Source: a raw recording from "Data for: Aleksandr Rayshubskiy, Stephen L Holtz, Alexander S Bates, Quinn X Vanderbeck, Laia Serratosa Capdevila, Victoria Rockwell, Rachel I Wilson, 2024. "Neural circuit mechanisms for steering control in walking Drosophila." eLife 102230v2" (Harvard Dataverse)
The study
The archive includes volumetric two-photon imaging of the central complex in living Drosophila, inferred to be tethered on a ball: 177 trials of 60.5 s from four experimental and four control flies. Labels suggest GCaMP6f (brighter when calcium rises) in E-PG compass neurons, with pump puffs (presumably ATP) meant to activate P-EN1 neurons through the channel P2X2.

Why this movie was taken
It is one of the control trials, inferred to carry P2X2 without the P-EN1 driver; it was not chosen for what it shows. Top: green is inferred GCaMP6f, magenta the red detector (source unknown). Bottom: green dF/F of the same field, black-red-yellow-white for 0 to 1.4, relative to each pixel's 20th percentile. 250 frames, 0.2421 s apart. Inferred puffs at 2.3, 12.6, 21.3, 28.7, 36.7, 45.1 and 54.1 s; substance, dose and site are not recorded. Each frame averages 3 volumes of 16 planes, so depths overlap. It is smoothed and not motion-corrected, so brain movement can change dF/F. Neuropil, orientation and scale are not given; walking is not shown.

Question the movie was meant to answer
In a fly without the P-EN1 driver, how does the green signal behave over time and place, and does it change around the puffs?

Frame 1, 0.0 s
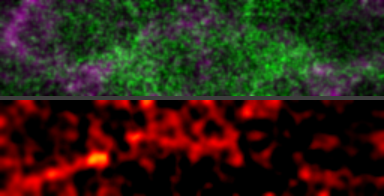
The neurons being filmed are probably E-PG compass neurons, whose GCaMP6f signal brightens as calcium rises. In other work, E-PG cells hold a bump of activity in the ellipsoid body that tracks heading, and copy it to both halves of the protocerebral bridge. There they drive P-EN neurons, which project back to the ellipsoid body with an offset, so that turning shifts the bump [PMC5440168]. Puffing ATP onto P-EN1 cells that express P2X2 should depolarize them and push the compass. This fly presumably lacks the driver, so no cell should carry the channel, and any change after a puff would point to ATP itself, pressure, brain movement or spontaneous activity.

Now, about 2 s before the first puff, the neuropil shows low, patchy calcium. GCaMP6f fills a broad band with two brighter lobes around a dimmer centre. This is probably the donut-shaped ellipsoid body, where E-PG dendrites lie, with its base cut off by the field edge. The thin neurites leaving it, including a long outer process beside one lobe, could be axons bound for the bridge and gall. The strongest dF/F is a small spot at the edge of the opposite lobe, with a streak running outward, and weaker activity crosses the middle. Both lobes are about equally bright, which probably reflects dense neurites more than firing. One noisy frame cannot establish a heading bump.

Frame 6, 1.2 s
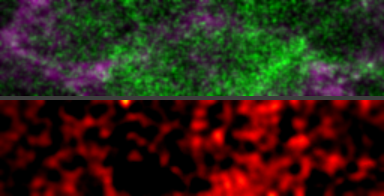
Calcium probably rises in neurites of the lobe beside the outer process and in the adjoining base of the ring, about a second before the first puff, so this change is spontaneous with respect to the stimulus. From about 0.7 s, dF/F spreads through this region. It is strongest at 1.0 s at the base, then persists more diffusely at 1.2 s, while GCaMP6f brightens along an oblique band in the lobe. The opposite lobe stays near or below its baseline. One active sector with a quiet opposite side is what a single E-PG bump in the ellipsoid body would give, and a shift of the bump as the fly turns could produce the rise, but walking is not shown.

The initial spot and streak faded within one frame, so they were more likely movement or noise than sustained firing. The red-marked structures look grainy from frame to frame but shift very little, so movement is unlikely to explain the whole of the later rise.

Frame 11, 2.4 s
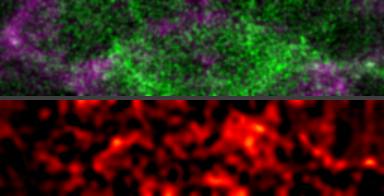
Calcium in the more active lobe probably regroups rather than simply building up, and the regrouping seems to begin before the first puff could act. Activity at the lobe's midline-side margin peaks near 1.7 s, along with a small outer spot. dF/F then drops across the lobe at 1.9 s, and by 2.2 s a compact patch occupies the lobe's interior. The patch persists at 2.4 s without obvious growth, so this first frame after the puff (about 2.3 s) shows no clear added response. Because each frame averages three volumes, the 2.2 s frame might overlap the puff.

The opposite lobe, near baseline earlier, now shows a weak streak along its edge, and the outer process has a bright spot. These could be a faint second site of E-PG activity, but thin signals along structural borders are also what a small brain shift would produce. Persistence over two frames makes the compact patch the better candidate for real, spontaneous firing; linking it to heading would require the walking record.

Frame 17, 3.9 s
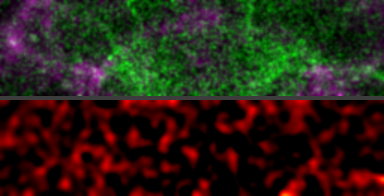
Calcium in the more active lobe falls back toward baseline after the first puff, so these presumed E-PG neurites show no sustained excitation in the 1.6 s after it. The compact patch breaks into small spots by 2.7 s and is largely gone by 2.9 s. That is fast, but plausible for GCaMP6f once a brief bout of firing stops. Weaker activity lingers toward the lobe's outer side until about 3.2 s, and by 3.9 s most of the lobe is quiet. The opposite lobe instead rises weakly from 2.4 to 3.4 s, to roughly 0.1 to 0.15 dF/F, and then falls back. A bump moving on around the ring could do this, but the rise is diffuse and also touches the arc between the lobes. Its start just after the puff leaves a small puff effect possible.

The outer process behaves differently: its dF/F is high from 2.7 to 3.4 s, drops at 3.6 s and partly returns at 3.9 s, lower along the process. Its timing would also allow a puff effect, but a bright spot was already there at 2.4 s, and a thin neurite is easily displaced by brain movement, including any caused by puff pressure. The opposite lobe's edge streak vanished by 2.7 s, favouring movement or noise there.

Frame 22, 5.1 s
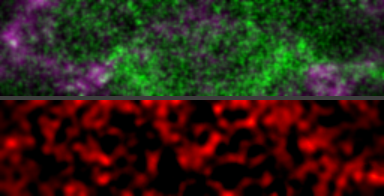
The presumed E-PG neurites stay close to baseline 1.6 to 2.8 s after the first puff, with no delayed calcium rise that persists. Weak dF/F spots change place from frame to frame, and even the brightest at 4.4 and 4.6 s last only one frame, so they are probably noise or small movements.

At 4.9 s, activity is somewhat stronger in the lobe beside the outer process and near the opposite lobe's outer border. This could be a brief two-sided bout of firing, but both sites have largely faded by 5.1 s. GCaMP6f usually decays more slowly than that after a strong burst, so one frame is weak evidence for a paired bump.

The outer process weakens from 4.1 s and is only modestly raised at 5.1 s. Its earlier signal therefore did not become a lasting response, although a transient puff or movement effect remains possible.

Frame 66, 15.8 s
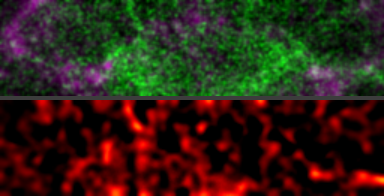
The presumed E-PG neurites fire two strong bouts before the second puff, both at the base of the ring between the lobes. The first rises abruptly at 6.3 s, peaks near 6.6 s at about 0.8 dF/F and fades by about 8.7 s, as weaker activity appears inside the lobe beside the outer process. The second builds from 10.9 s, peaks near 11.6 s at about 0.6 and has almost gone by 12.6 s, when the puff arrives. Neither can be a response to that puff, and the first begins 4 s after the previous one. The brain jolts briefly near 6.8 s, but calcium was already high and stayed high afterwards, so movement does not explain the bout. Activity at the field edge means part of the active sector may be out of view.

During these bouts GCaMP6f joins the lobes in an arc around a dimmer centre. One active sector on a ring is what a heading bump would look like, although walking is not shown.

After the puff the base is quiet while the opposite lobe's base is weakly raised until about 14 s. It was already raised during the bout, so activity shifting around the ring explains this at least as well as a puff effect. From 15.3 s the opposite lobe rises again. The outer process and a thin upper neurite brighten at 15.8 s, but their narrow shape suggests displacement.

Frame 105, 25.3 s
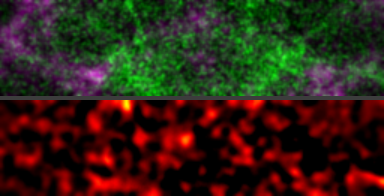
The presumed E-PG neurites fire two strong bouts, one well before the third puff (about 21.3 s) and one just after it. In the first, weak calcium in the opposite lobe and its base at 15.8 to 16.2 s gives way to strong activity at the base, nearer the outer process. It peaks near 17.0 s at about 0.9 dF/F and ends by 18.2 s. No puff came in the 3 s before it, so it is spontaneous with respect to the stimulus.

The second is the strongest rise so far. The base is still at baseline at 21.4 s, strong dF/F occupies it by 22.1 s, and it saturates from 22.4 s, peaking near 1.2 while GCaMP6f brightens into the adjoining lobe. It shrinks by 23.3 s and is gone by 24.1 s, leaving weak activity in the opposite lobe's base. The delay fits a puff effect, but the first two puffs evoked nothing similar, and bouts at this site have peaked about 5 s apart (near 6.6, 11.6, 17.0 and 22.6 s), so this one arrived when it was due. Chance overlap with a recurring bout, perhaps a heading bump returning to this sector, is therefore likely. The red-marked structures shift little, so movement does not explain it. Without P2X2 in P-EN1, direct activation of those cells is not expected.

By 25.3 s only scattered spots and the two thin neurites remain raised.

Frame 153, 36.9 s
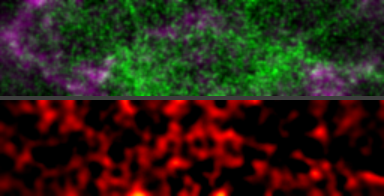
The presumed E-PG neurites fire two more strong bouts, and in both the active site passes from the base beside the outer process toward the opposite lobe, as a heading bump would during a turn. The first rises at 27.2 s, holds at about 0.6 to 0.8 dF/F and collapses at 28.7 s, as the fourth puff arrives. As it ends, the opposite lobe's base rises to about 0.4 at 29.2 s. The decline had started in the last frame or so before the puff, so a handover along the ring fits better than suppression by the puff, though the coincidence prevents certainty.

At 31.3 to 31.8 s calcium is weakly raised in the opposite lobe's base. By 32.6 to 33.0 s a saturating patch, bright in raw GCaMP6f too, fills the base on the side of the lobe next to the outer process. It peaks near 1.45, the highest so far, weakens and spreads toward the opposite lobe by 33.8 s, lies mostly there at 34.5 to 35.0 s, and fades by 35.7 to 36.2 s. Simple GCaMP6f decay would not move it, and one patch travelling along the ring is what the ellipsoid body would show. Streaks along the lobe border at 33.8 to 34.5 s may reflect some movement or active neurites.

This peak comes about 4 s after the fourth puff and about 5 s after the previous bout, which supports recurring activity rather than a puff effect. At 36.9 s, just after the fifth puff, the neurites are mostly quiet, but it is too early to exclude a response.

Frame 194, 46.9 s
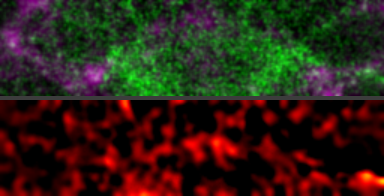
The presumed E-PG neurites fire two strong bouts between the fifth puff (about 36.7 s) and the sixth (about 45.1 s). In the first, calcium at the base beside the outer process rises abruptly near 38.1 s, saturates and peaks at about 1.3 dF/F near 38.9 s. By 39.6 to 40.1 s only modest activity remains, spread into the opposite lobe's base. Its onset, about 1.3 s after the puff, would fit a delayed response, but it is also about when the next bout was due, nearly 6 s after the last.

In the second, the active site moves both ways across the midline. The opposite lobe's base is raised by 41.8 s and saturates at 42.5 s. By 43.0 s the strongest patch is across the midline, and at 43.7 s it extends into the lobe beside the outer process. It weakens and spreads back by 44.2 s, leaving modest activity in the opposite lobe until about 45 s. One side goes quiet as the other peaks, which a heading bump moved by endogenous P-EN drive, with inhibition silencing the side it leaves, would explain. Separate groups firing in turn could look similar without walking data. The brain jolts briefly near 43.4 s, but the crossing is already complete.

This bout peaks about 6 s after the fifth puff, which again favours recurring activity. From 45.7 to 46.9 s the base stays quiet, so the sixth puff evokes no clear early response. The outer process is raised at 46.9 s, but it was also raised before that puff.

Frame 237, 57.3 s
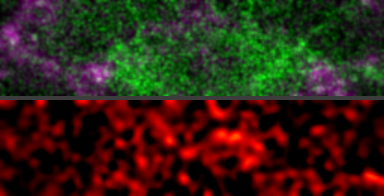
The presumed E-PG neurites fire two strong bouts, about 4 s after the sixth puff and around the seventh (about 54.1 s). In the first, calcium rises on both sides of the midline from about 48.6 s. The active site spans the base at 49.1 to 49.3 s, with the opposite lobe's base at about 0.45 dF/F, then lies nearer the outer process and peaks at about 0.9 near 49.6 s. It ends by about 50.6 s, leaving weaker activity in the opposite lobe's flank until about 51.3 s. The long delay after the sixth puff makes a direct response unlikely.

The second starts before the seventh puff, so the puff cannot have triggered it if the inferred time is right. Calcium spans the midline at the base by 53.5 s and saturates by 54.2 s. The active site shifts toward the lobe beside the outer process as it peaks near 54.6 s at about 1.4, shrinks by 55.4 s and has nearly gone by 56.1 s. This shift again resembles a moving heading bump, though the puff could still have altered its strength or path. The red-marked structures shift slightly near 53.7 s, so brain movement may add to the onset, but it is too small to explain the later peak. Border streaks from 54.2 to 55.4 s may likewise be movement.

The onset before this puff makes the bout after the third look more like coincidence. By 57.3 s the base is quiet, and only weak activity remains in the arc away from it, with no sustained response.

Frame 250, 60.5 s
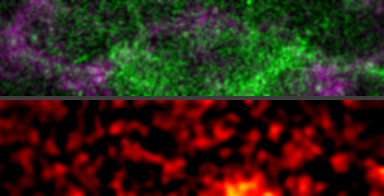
The presumed E-PG neurites leave the base of the ring quiet for about 3 s, then probably begin another strong bout as the recording ends. At first, from about 57.3 to 58.1 s, dF/F is weakly raised, to about 0.15, along the arc of the ring away from the base. That is where a single bump could sit while the base is silent, though the rise is small. The opposite lobe brightens for a single frame at 59.3 s, and otherwise dF/F only flickers to 60.0 s. At 60.5 s a patch of high calcium occupies the base on the side of the lobe beside the outer process, and raw GCaMP6f brightens there and along the oblique band into that lobe. The red-marked structures shift little, which favours firing over movement, but a single frame cannot show whether this patch would persist or travel.

It appears about 6 s after both the seventh puff and the previous bout, too late for a direct response. Strong bouts have come before, around or several seconds after puffs, with no consistent delay, so this control shows recurring activity rather than a reliable puff effect. Recurrence at one base site could mean a heading bump repeatedly passing it, but that remains a guess without walking data.

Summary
In other work, E-PG neurons hold a localized bump of activity in the donut-shaped ellipsoid body that tracks heading, and P-EN neurons shift it during turns [PMC5440168]. The cells here are presumed E-PG. The dim-centred ring, cut off at its base by the field edge, is probably the ellipsoid body.

Calcium first shows a weak bout near 1.7 s, then strong bouts at the base between the lobes, peaking near 6.6, 11.6, 17, 22.5, 28, 33, 39, 43, 49.5 and 54.5 s. Most last 1 to 2.5 s and fall back to baseline; another probably begins at 60.5 s. The active site often moves. It passed from the base beside the outer process toward the opposite lobe at 28 to 29 s and 33 to 35 s, went across and back at 42 to 44 s, and moved toward the outer process at 53.5 to 54.5 s. When the base is quiet, the opposite lobe and the arc away from the base are slightly brighter than during bouts. A single bump shifting around the ring would explain this, although groups of neurites firing in turn could look similar. Red-marked structures rarely move by more than a pixel, so brain movement cannot explain the bouts.

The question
Partly answered. In this control, GCaMP6f fluctuates strongly without a consistent relation to the puffs. Averaged over the seven puffs, the base is no brighter in the 2 s after a puff than in the second before. The first puff (2.3 s) falls late in a weak bout, the second (12.6 s) and fourth (28.7 s) near the end of strong ones, and the seventh (54.1 s) during one that had started by 53.5 s. The third (21.3 s) and fifth (36.7 s) precede bouts by about 0.5 to 1.5 s, whereas none follows the sixth (45.1 s) until about 48.6 s. By contrast, in a trial from a fly inferred to carry P2X2 in P-EN1, every puff was followed within about a second by a rise of 3 to 5 dF/F at the base. A small effect on timing, strength or bump position here cannot be excluded from one trial with inferred puff times and no walking record.

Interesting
1. Bouts recur about every 5.3 s (4.4 to 6.5 s), although puffs are about 7 to 10 s apart. In another trial from this fly, with puffs at other times, the base has the same period and, from about 17 s, peaks at nearly the same times after the trial start. This suggests that something tied to the trial clock, such as a moving visual scene, carries the bump around; E-PG activity is strongly influenced by visual cues [PMC5440168]. A steady turning habit that aligned by chance is possible with only two trials, and two trials from another control fly lacked the rhythm. The visual display record and ball rotation would decide.

2. The active site crosses the midline in different directions, and in several later bouts it ends on the side of the opposite lobe. Intervals from about 22 s tend to alternate longer and shorter, so two bouts may make one cycle of about 10.7 s. A bump swinging back and forth past the base would explain this better than steady circling. My confidence is low to moderate. Activity around the whole ring, compared with heading and any display, would test it.

3. Bouts at the base are weaker before about 20 s than in most later ones, and the same is true in the other trial from this fly. Baseline GCaMP6f at the base is steady, so slow drift of tissue into view is unlikely. A change in arousal, walking or visual input during the trial could raise E-PG activity. My confidence in any one cause is low. Walking speed and more trials from this fly would distinguish them.

